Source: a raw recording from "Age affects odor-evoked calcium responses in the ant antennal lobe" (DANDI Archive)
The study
The authors image the antennal lobe of living clonal raider ants (Ooceraea biroi) to ask whether odour coding differs between young, nurse-like ants (about two weeks old) and older, forager-like ants (about two months old). The collection covers five general odorants and two alarm pheromones at 3% or 48%, and paraffin oil solvent.

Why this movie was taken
It is one trial of many, not chosen for what it shows. A 16-day-old worker (ie1-DsRed, ObirOrco-QF2, 15xQUAS-GCaMP6s) receives 48% 4-methyl-3-heptanol, an alarm pheromone, triggered from 2.4 to 7.4 s. GCaMP6s reports calcium in Orco-positive olfactory sensory axons in the glomeruli. Two-photon, right lobe; up lateral, right anterior. Top row: mean of 4 planes 25-70 µm deep; bottom: mean of 4 planes 85-130 µm deep. Left: fluorescence, contrast set per row. Right: dF/F against the first 3 volumes (dark grey none, brighter a rise, black a fall). 40 volumes, 1.21 s apart, 0-47.18 s; 0.385 µm pixels. Only 8 of 33 planes are used, so glomeruli elsewhere are missed. Alignment is in x and y only: depth shifts can cause flicker or lobe-wide mottling, and bleaching slow dimming.

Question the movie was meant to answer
Does calcium in the glomeruli change around the odour period in this young ant and, if so, where, when and for how long?

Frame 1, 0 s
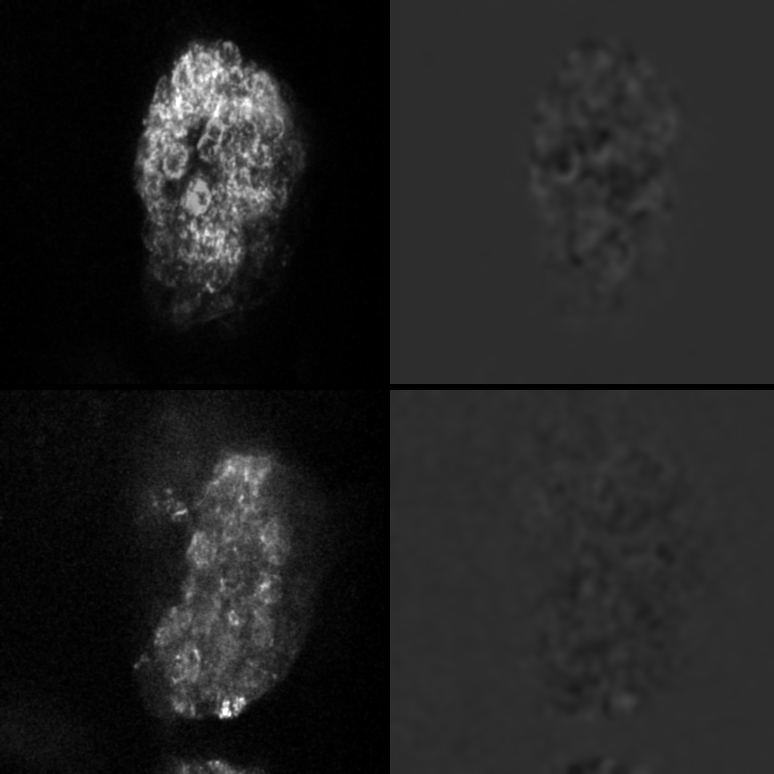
The antennal lobe is the ant brain's first relay for smell. Olfactory sensory neurons in the antenna send axons here, and, as known from other insects, those expressing the same odorant receptor generally converge on one glomerulus, where they synapse onto projection and local neurons. Ants have greatly expanded this receptor family, so hundreds of small glomeruli are packed together. Receptors that bind an odorant open channels formed with Orco; spikes then travel to the axon terminals, where calcium enters and drives transmitter release. GCaMP6s reports that calcium, so the signal reflects sensory input rather than the lobe's output. The trial asks which glomeruli, if any, a strong pulse of alarm pheromone recruits in a young worker.

The odour has not yet been triggered, and the axons are at rest. Their baseline fluorescence outlines rounded glomeruli in both slabs, several with brighter rims, where incoming axons probably concentrate. One compact glomerulus near the middle of the shallow slab is strikingly bright, but this could mean dense axons or high expression as much as raised resting calcium. The dF/F shows only weak, fine mottling and no distinct glomerular activation, as expected because this volume helps define the baseline; the mottling is probably noise or slight movement.

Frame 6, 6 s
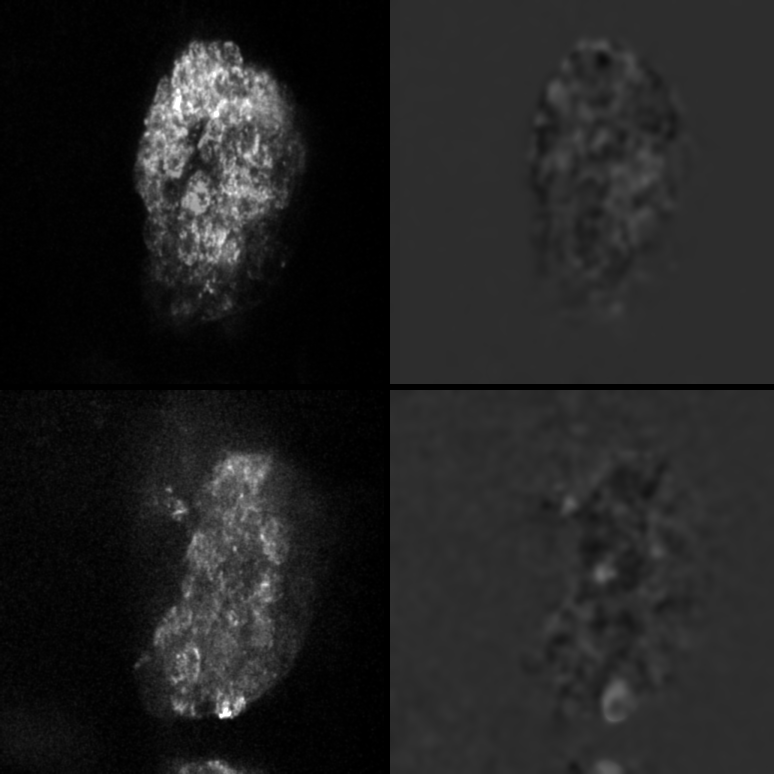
A small patch of sensory axon terminals, about the size of a small glomerulus, has probably begun responding to the alarm pheromone. It lies near the middle of the deep slab, where dF/F is flat at 2 s, faintly raised by 4 s, clear at 5 s and still raised at 6 s, with raw fluorescence roughly a third above its start. That onset follows the trigger by one or two volumes, as expected if odour reaches the antenna, Orco-containing receptors depolarise the neurons, and spikes bring calcium into their terminals. A weaker spot at the anterior margin over the same volumes is a less certain second candidate.

At the medial edge a ring lights up at 6 s, probably the first calcium entering a second, larger glomerulus: its raw fluorescence is about 14% up, several times its earlier scatter. Its centre had dipped by a similar amount at 2 s, before odour could act, so one volume alone cannot exclude a depth shift. The shallow slab shows only changing mottle, with no distinct glomerulus activated. So even at 48%, input looks sparse in the sampled planes, not lobe-wide.

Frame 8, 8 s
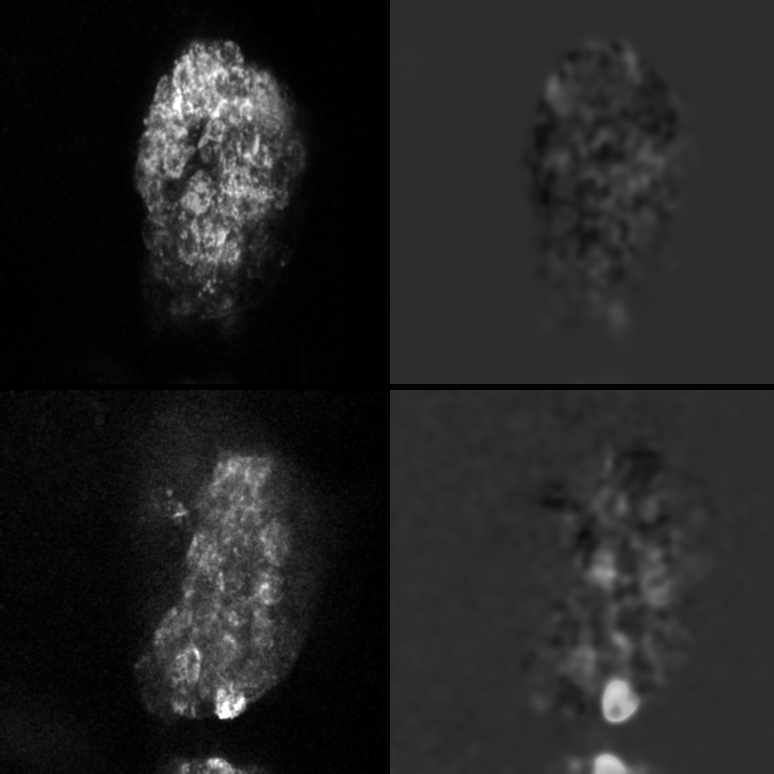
One glomerulus at the medial edge of the deep slab is now strongly activated. Between 6 and 8 s its dF/F fills in from a ring to a nearly solid, sharply bounded patch, while raw fluorescence expands from a bright spot into a rounded glomerulus and roughly doubles where it is not saturated, more than a small depth shift should produce. A dim notch overlies the spot that was already bright, where high baseline or saturation would shrink the fractional rise. Calcium is probably accumulating across one receptor type's terminals; it remains high after the trigger ends, plausibly through lingering odour and slow GCaMP6s decay.

The central patch persists. At the anterior margin a separate, glomerulus-sized ring appears at 7 s, about 12 µm medial to the earlier spot, so the two are probably different glomeruli; the ring is less defined at 8 s. Tissue beyond the medial edge brightens in parallel, but whether it is a separate glomerulus is unclear. Weaker new patches at 8 s could reflect movement, like the shallow mottling, or the first faint input elsewhere. Strong input still looks sparse, with less than a tenth of the rest of the deep slab clearly raised.

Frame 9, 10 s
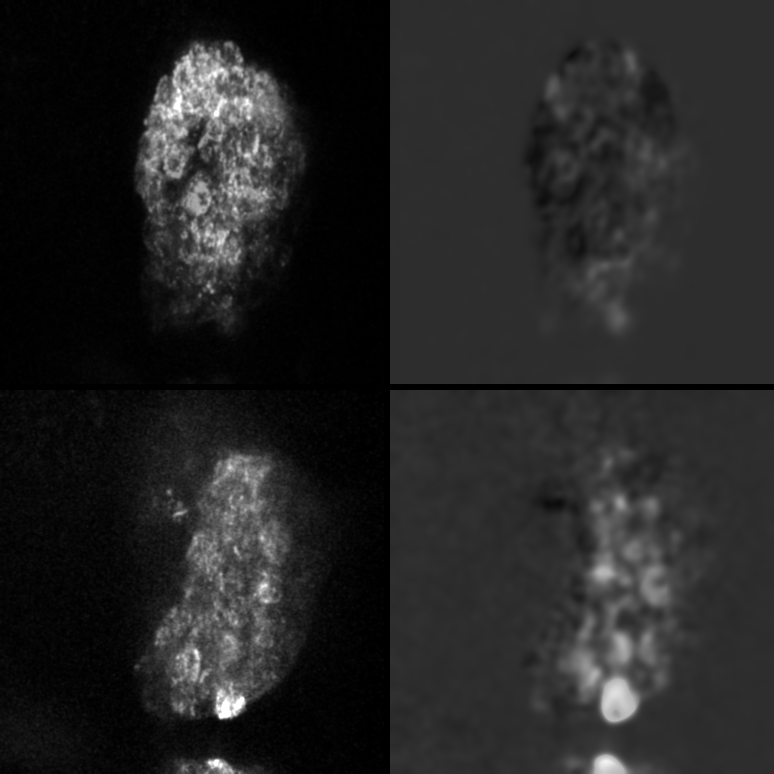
Sensory input is now spreading well beyond the strongly driven medial glomerulus, more than two seconds after the trigger ended. Between 8 and 10 s the rest of the deep slab brightens by about 17% on average, and the share of it that is clearly raised grows from under a tenth to over a quarter. The central patch strengthens, the anterior-margin ring sharpens in both dF/F and raw fluorescence, two crescents just lateral to the strong glomerulus and a posterior neighbour brighten, and new patches appear toward the lateral end. The strong glomerulus itself gains a little more and approaches a plateau. Receptors with weaker affinity responding as odour builds up at the antenna would give this order, though the delay is long and its cause is a guess.

A depth shift is a poorer explanation for so broad a gain. The shallow slab's texture has moved no further from its start than at 6 to 7 s, when most of the deep slab was flat, and its average brightness has not changed. The shallow slab's medial end also brightens, which could be weak input there, light from responding tissue just below, or a small shift; no distinct glomerulus stands out in it. Whether the broad signal decays with the odour will be the test.

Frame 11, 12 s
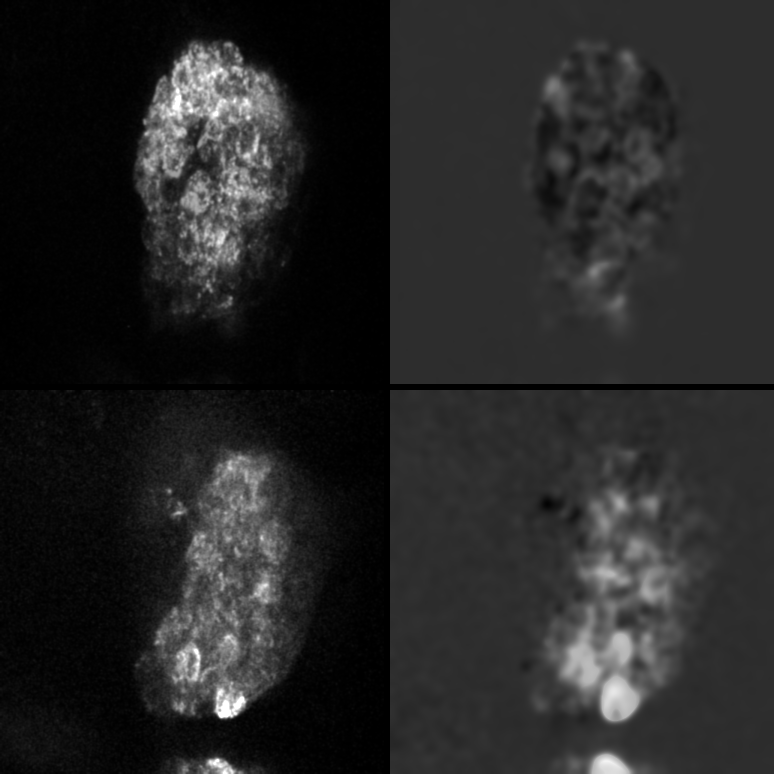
Calcium is still climbing across much of the deep slab nearly five seconds after the trigger ended, while the strongly driven glomerulus sits near its plateau. The neighbour just lateral to it fills from a crescent into a compact patch between 10 and 11 s and holds at 12 s. The posterior neighbour brightens at each step, and its rim stands out in raw fluorescence at 12 s around a dark core. In honeybees, sensory axon branches lie mainly in the outer regions of glomeruli (PMC4148592), so a bright rim suits axonal input. Slow GCaMP6s decay cannot explain a continuing rise; lingering odour acting on less sensitive receptors could.

The wider signal grows too, until nearly half of the remaining deep slab is clearly raised and its average gain reaches about 25%. Drift contributes mottle, but it does not account for the gain: at 11 s the shallow slab's texture is close to its starting state and its average brightness is unchanged. The shallow slab's medial end keeps brightening in a patchy way, without one distinct glomerulus. The movie therefore supports a broad, weaker recruitment in the deep planes around one strong input, none of which has clearly decayed.

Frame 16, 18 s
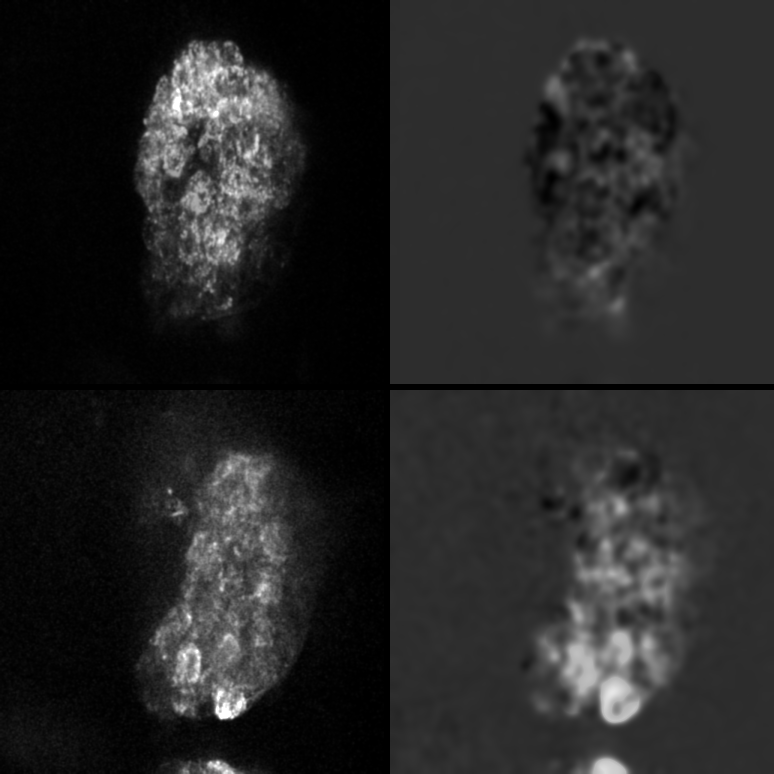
The strongly driven medial glomerulus has begun to lose calcium, about eight to ten seconds after the trigger ended. Its plateau holds to about 16 s even in terminals that are not saturated, then falls; dF/F dims most in the middle, leaving a bright rim around a mottled core by 18 s, with its outline hardly changed. That slow decline outlasts what GCaMP6s decay after a brief input would usually give, so its axons were probably kept firing by lingering odour that is now clearing or by slow receptor shut-off. In Drosophila, calcium in sensory terminals also stays high throughout a prolonged odour, adapting less than firing at the antenna (PMC6581506). The rim may persist because terminals are denser there, or because the core's high baseline limits its fractional signal.

The two neighbours have stopped gaining, and the lateral one begins to slip at 18 s with a darker centre.

The weaker patches across the deep slab hold together as a broad plateau about a quarter above baseline. At 17 s the shallow slab's texture swings back close to its starting state, yet the deep signals stay fully raised, so displacement is not what lifts them. A dark spot deepening at the lateral end and fluctuating shallow mottle still look like local drift.

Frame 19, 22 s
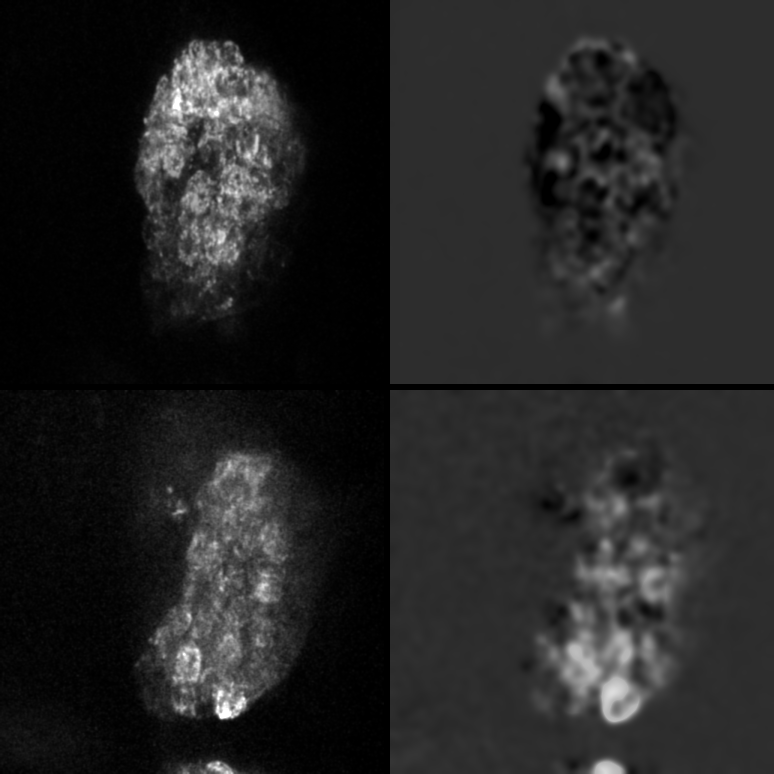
Calcium is now falling in the medial cluster, about 12 to 15 seconds after the trigger ended. The lateral neighbour drops close behind the strong glomerulus and proportionally further: its core darkens until a horseshoe remains, losing about a fifth of its rise between 18 and 19 s. The posterior neighbour lags, losing only about a tenth as it breaks from a broad bright patch into narrower streaks by 22 s. The strong glomerulus fades modestly, keeping its bright rim and well-defined outline. A staggered, gradual decline suits odour slowly clearing from the antenna, with inputs from less sensitive receptors dropping out first, though slow receptor shut-off remains possible.

The weaker signals across the rest of the deep slab slip a little, but the shallow slab dims by a similar amount, so bleaching could account for most of that loss and the broad input is probably still present. At 22 s the anterior-margin ring sharpens, but the lateral neighbour and central patch tick upward in the same volume, so this looks like a shared flicker from movement and not renewed input to one glomerulus. The shallow slab's texture shifts further, with its medial end still faintly raised and no distinct activated glomerulus.

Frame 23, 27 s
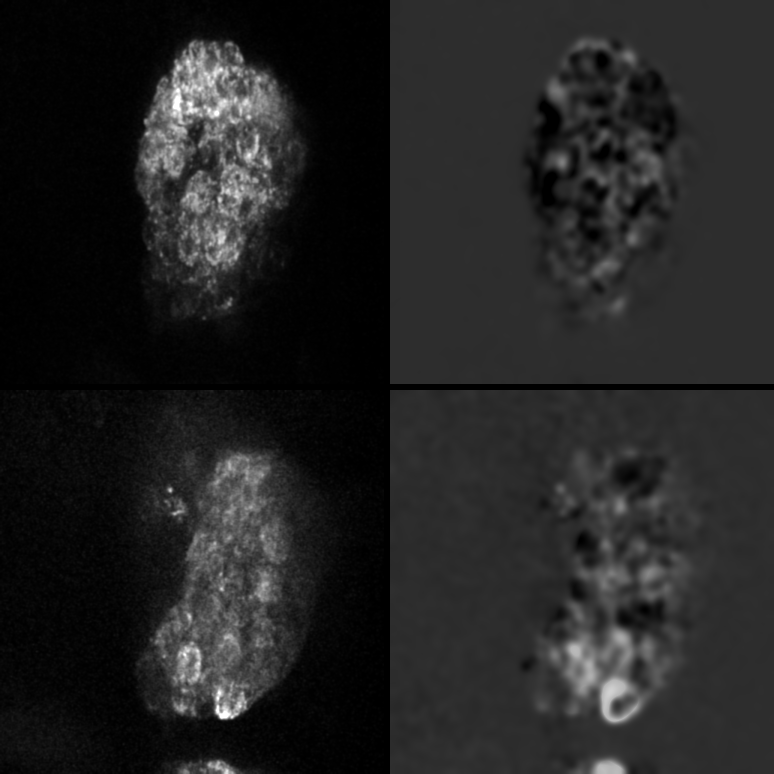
Calcium is falling across the whole deep slab, in the strong glomerulus and in the broad, weaker signal together. The share of the slab that is clearly raised drops from about a third to a fifth over these five seconds, faster than the shallow slab dims, so bleaching alone does not explain it. A common decline is what fading odour at the antenna would produce.

In the strongly driven medial glomerulus the dark notch widens until part of the core sits close to baseline, while a bright rim, thickest posteriorly, persists about 20 s after the trigger ended; its raw fluorescence also dims. Terminals in the rim are probably still receiving input from lingering odour, or clearing calcium slowly. The core may only look recovered sooner: it was already bright at rest and had dipped on its own before the odour, so a small displacement darkens it easily.

The lateral neighbour thins to a dimmer ring around a darker centre, and the posterior one fades more slowly. The anterior-margin ring blurs and dims in both dF/F and raw fluorescence, as does the central patch. Dark patches deepen beside them, so drift probably adds to the fall. The shallow slab still shows no distinct activated glomerulus, and its medial end fades slightly.

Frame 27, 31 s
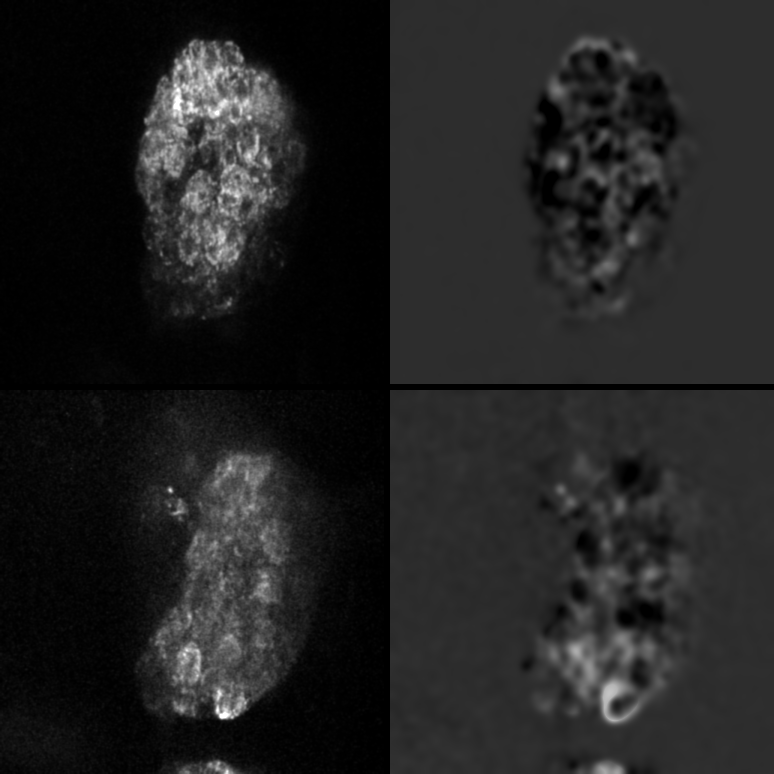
Calcium keeps draining from the medial cluster, slowly and without any new recruitment. In the strongly driven glomerulus the rim thins and dims, most on its anterior side, leaving a posterior arc around a core near baseline; about 24 s after the trigger ended, it is still the clearest signal in the lobe. The lateral neighbour's ring breaks into faint fragments, while the posterior one fades more gradually. Such a tail is long for GCaMP6s decay alone, so residual odour or slow receptor shut-off probably still drives some terminals.

The tissue beyond the medial edge, separated by a dark gap, dims in parallel, as it earlier brightened in parallel. It may be the left lobe across the midline, with a matching glomerulus receiving the same input from the other antenna, though its identity is unconfirmed.

The broad signal is nearly spent: averaged over the rest of the deep slab, fluorescence is back at its starting level, or about a tenth above it once dimming like that of the shallow slab is allowed for. The central patch and anterior ring weaken further, but neighbouring dark patches persist or deepen, so drift or bleaching may contribute. The shallow slab's mottle barely changes and looks like drift, apart from a fading trace at its medial end.

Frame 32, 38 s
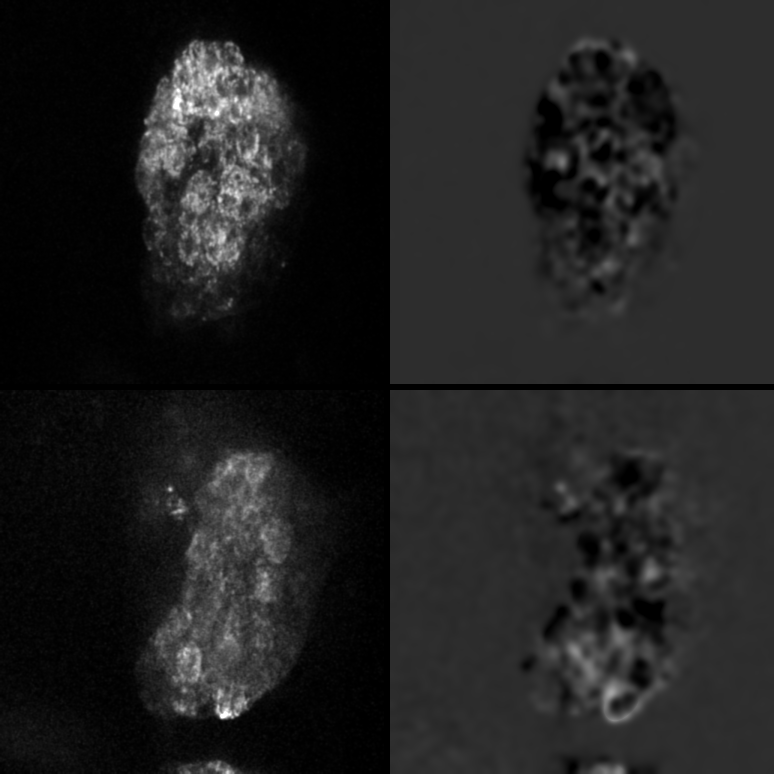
The strongly driven medial glomerulus is approaching rest, with some calcium still raised about 30 s after the trigger ended. Its posterior arc stays fairly bright to 36 s, then thins at 38 s to a narrow ring around a core near or below baseline. That last step is not purely calcium: the rim also dipped at 33 s and recovered, so small depth shifts are riding on the slow decay. Its terminals are probably in the last phase of clearing calcium, with any lingering odour now driving them only weakly.

The lateral and posterior neighbours dim to diffuse streaks, and the tissue beyond the medial edge fades a little too. At the anterior margin, the ring gives way to a small, brighter patch at 38 s, while nearby rounded outlines sharpen in raw fluorescence. With dark patches persisting or spreading around it, drift is likelier than renewed input. The shallow slab still shows no activated glomerulus, only slightly darker mottle, consistent with drift or bleaching.

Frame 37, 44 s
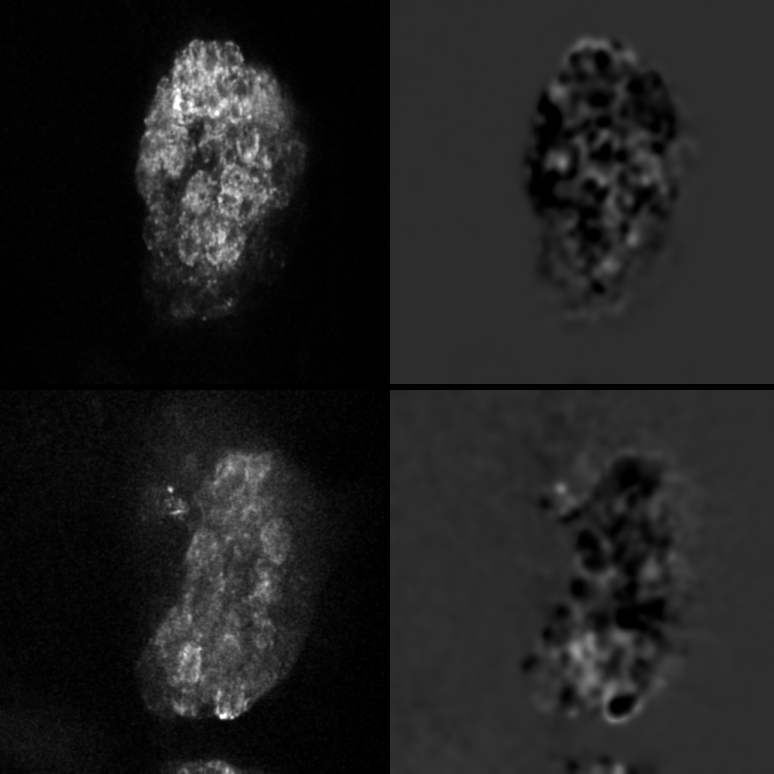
The strongly driven medial glomerulus has nearly finished its response, about 36 s after the trigger ended. Its rim strengthens slightly on the posterior side at 39 s, then thins and dims unevenly to a faint ring by 44 s, while its core falls clearly below baseline. The terminals have probably cleared most of their added calcium, although a post-stimulus drop in spontaneous firing could also darken the core. Bleaching or depth drift is likelier, because dark patches widen through much of the deep slab, including areas that had shared the broad rise, and the shallow slab has dimmed by about a tenth. The late rim is therefore a poor measure of how much calcium remains.

The matching tissue beyond the medial edge rebounds at 39 s from a one-volume dip at 38 s and then fades, so that flare is probably movement; the anterior-margin patch dims. The posterior neighbour keeps mottled streaks about a fifth above its starting fluorescence that do not steadily fall, so its slow tail may be residual input or drift. The shallow slab's mottle is almost unchanged, with no activated glomerulus.

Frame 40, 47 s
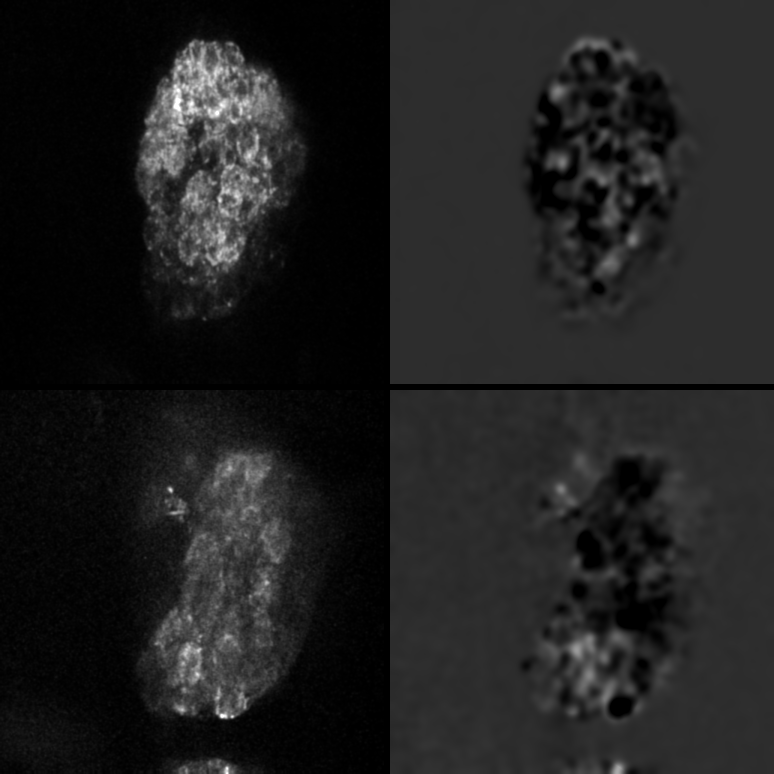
The strongly driven medial glomerulus has no clear raised calcium left, about 40 s after the trigger ended. Its thin rim breaks up over these volumes and has almost vanished by 47 s, while its core stays below baseline. The sensory terminals have probably cleared their added calcium, but the dark core cannot show suppressed firing on its own: dark patches also widen through the lateral deep slab and anterior outlines blur in raw fluorescence, as bleaching or depth drift would cause.

The rest of the deep slab has returned to its starting level once the shallow slab's dimming is allowed for. The posterior neighbour is the exception, staying about a fifth above its start without a steady fall; drift or a very slow tail could each explain it. The shallow slab barely changes and showed no distinct activated glomerulus, only a faint rise at its medial end that has gone.

Over the trial, the pheromone was followed by one strong, prolonged input at the medial edge and by a later, weaker rise across most of the deep slab that faded with it. Broad recruitment is therefore probable in these planes, although no solvent trial is shown here to prove that odour alone caused it. One trial in one young ant cannot show whether coding changes with age.

